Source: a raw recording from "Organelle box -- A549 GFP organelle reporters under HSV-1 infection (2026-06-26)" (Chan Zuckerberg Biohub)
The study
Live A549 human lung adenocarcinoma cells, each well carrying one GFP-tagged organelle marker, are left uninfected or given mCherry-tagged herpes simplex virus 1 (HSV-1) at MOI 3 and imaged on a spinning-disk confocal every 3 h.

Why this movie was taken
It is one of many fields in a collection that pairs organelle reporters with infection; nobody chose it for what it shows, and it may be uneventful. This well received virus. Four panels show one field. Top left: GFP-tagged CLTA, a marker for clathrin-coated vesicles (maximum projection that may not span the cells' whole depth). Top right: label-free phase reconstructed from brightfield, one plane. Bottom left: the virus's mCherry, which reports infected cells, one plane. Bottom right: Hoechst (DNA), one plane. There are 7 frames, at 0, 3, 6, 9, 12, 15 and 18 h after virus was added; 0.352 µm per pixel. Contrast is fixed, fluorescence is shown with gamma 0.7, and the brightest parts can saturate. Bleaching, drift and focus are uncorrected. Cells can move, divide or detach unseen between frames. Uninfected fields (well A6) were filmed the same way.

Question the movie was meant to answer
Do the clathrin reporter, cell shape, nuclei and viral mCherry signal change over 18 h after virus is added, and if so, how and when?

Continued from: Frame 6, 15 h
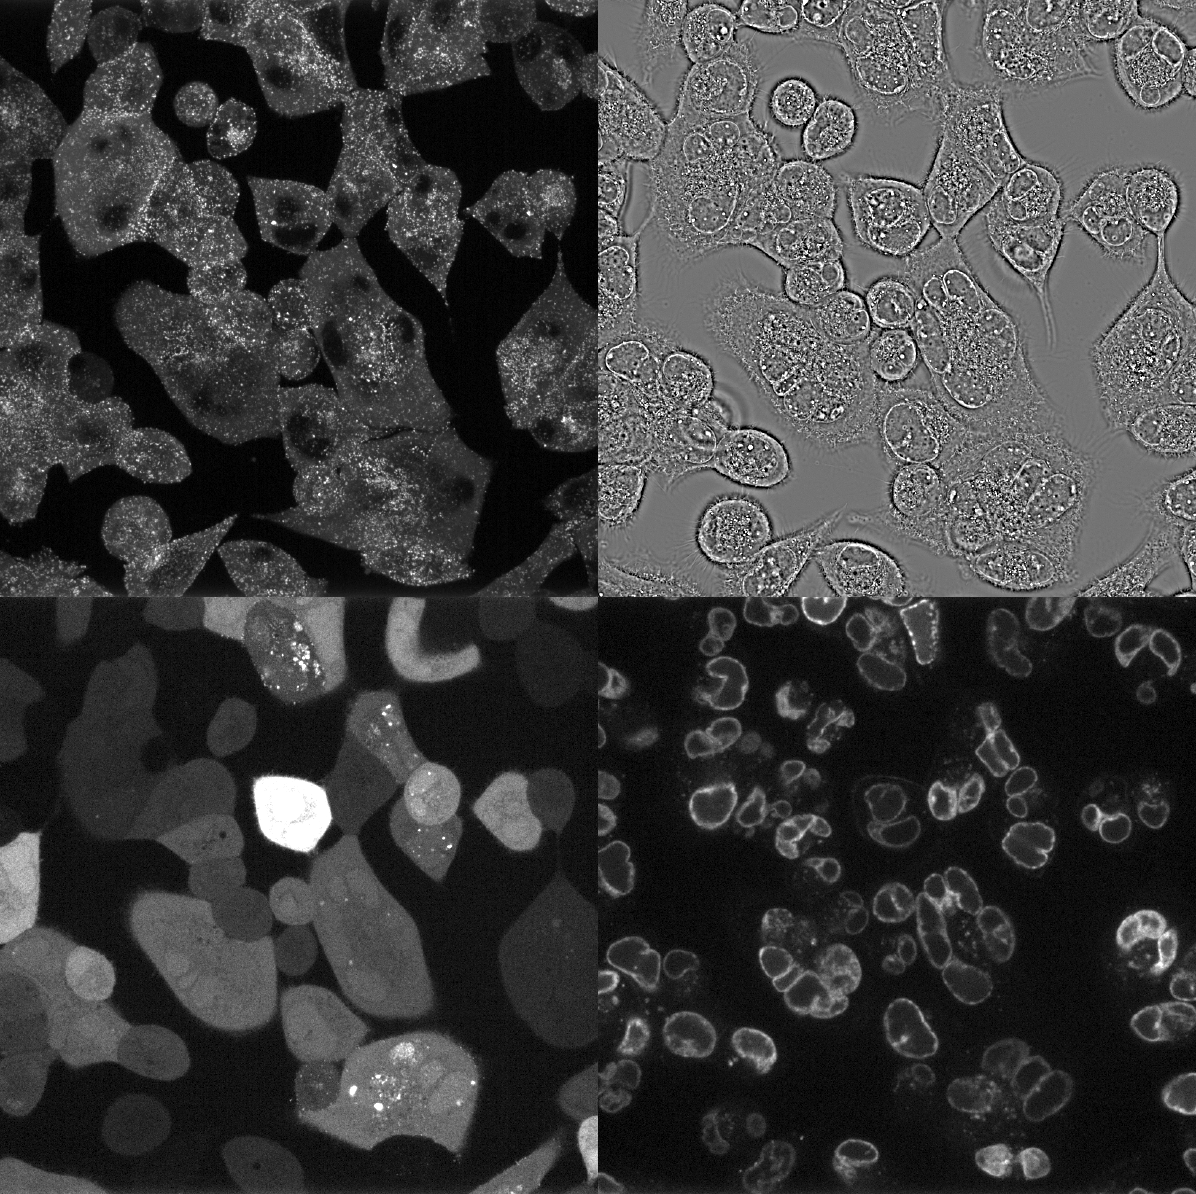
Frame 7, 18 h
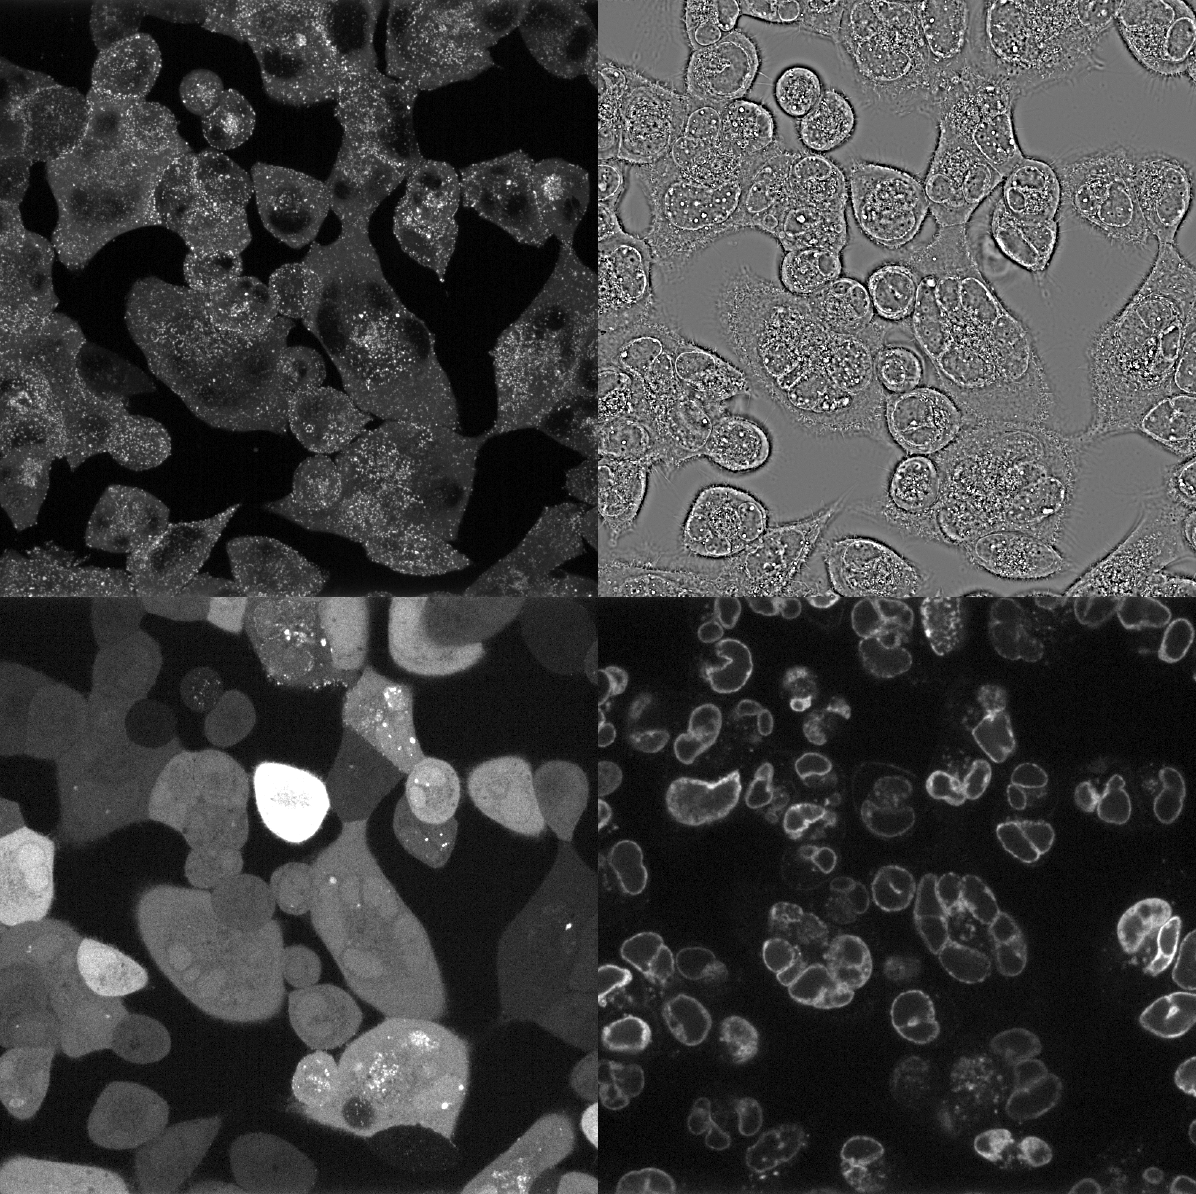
Infection is now maturing through steady viral protein build-up and some further cell merging, with no visible lysis. Two stacked cells that differed in mCherry at 15 h now share one outline with nearly even signal, a probable fusion, though overlap or each cell's own expression could contribute. A dim round cell beside the lower multinucleate cell has gained puncta and brightened about threefold, past that neighbour's level, while keeping its own round outline, so its own viral expression explains it better than mixing. Other touching cells keep sharp mCherry differences, so contact alone does not mix their cytoplasm. The saturated leader remains attached.

In the long multinucleate cell, hollow nuclei still ring a centre rich in CLTA puncta, so this arrangement is stable over 3 h. Motor transport along microtubules probably gathers nuclei and organelles this way. In the lower multinucleate cell, however, CLTA puncta look somewhat more evenly spread than at 15 h, so regrouping is not general.

A small round cell gained mCherry puncta with little diffuse signal, perhaps by internalising material. Strong compact CLTA clusters are now fewer than half as many as at 0 h, whereas uninfected fields keep theirs. Over 18 h, clathrin was rearranged rather than lost, while nuclei and mCherry changed more clearly.

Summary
HSV-1 turns the nucleus into a replication site while the host cell keeps its membrane-trafficking machinery, which the virus uses in other work for final envelopment. At 0 h the A549 cells formed a nearly confluent sheet with juxtanuclear CLTA clusters, dispersed puncta and no viral mCherry; 3 h was also dark, though cells were drawing in. By 6 h the sheet was pulling apart, a few cells held weak mCherry and some nuclei had chromatin pushed into rims, probably by replication compartments. mCherry marked about a fifth of the cell area at 9 h, nearly three-fifths at 12 h and most of it by 15 h, so expression was strongly asynchronous. Retraction levelled off by 9–12 h with about 70% of the field covered. Rimmed nuclei prevailed from 12 h. From 6–9 h onward, several cells probably fused into multinucleate cells; in one, built from at least three cells, nuclei ringed a CLTA-rich centre at 15–18 h. CLTA puncta lasted throughout, but strong compact clusters fell to fewer than half. The brightest cell stayed attached, and no lysis was visible.

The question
Yes for three readouts, partly for clathrin. Viral mCherry clearly rises from 6 h through 18 h. Nuclei change from filled to rimmed, first at 6 h, widely by 12–15 h. Cells retract from 3–6 h, many then rounding while others stay spread or probably merge. Uninfected fields over the same 18 h keep filled nuclei, no mCherry and a spreading, gap-closing sheet, and infected fields in this well and in well B6 repeat the changes, so all three go with virus treatment. Clathrin changes more slowly: puncta persist while compact juxtanuclear clusters give way to scattered puncta in many cells, with regrouping in some multinucleate ones. Uninfected cells keep their clusters, so this too goes with infection, but changing cell thickness, incomplete projection depth and possible bleaching prevent a firm claim about true dispersal or amount. The uninfected fields come from one well that started sparser.

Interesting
1. Cells retract before most show mCherry (3–6 h), unlike uninfected fields. Early viral proteins may weaken adhesion, or something in the inoculum may act directly. Timing and link to virus treatment are clear, cause uncertain. Compare UV-inactivated virus and mock inoculum, with an immediate-early reporter and adhesion staining.

2. Probable fusion is selective: multinucleate cells enlarge from 6–9 h onward, yet some touching neighbours keep sharp mCherry differences or a CLTA-marked boundary. Surface glycoprotein levels or a syncytial viral variant, such as one with altered glycoprotein B (PMC8472851), could explain this. I am moderately confident of fusion, although lobed or clustered nuclei existed at 0 h. Mix differently labelled cells, add a membrane marker, image faster, block glycoprotein B and sequence the virus. Microtubule disruption would test how nuclei form the ring.

3. Bright mCherry puncta appear in only some cells (9–18 h), including a small cell with little diffuse signal at 18 h. They could be viral assemblies, aggregates or lysosomal material. Presence is clear, identity unknown. Stain for capsid, envelope glycoproteins and LAMP1, and use correlative electron microscopy.

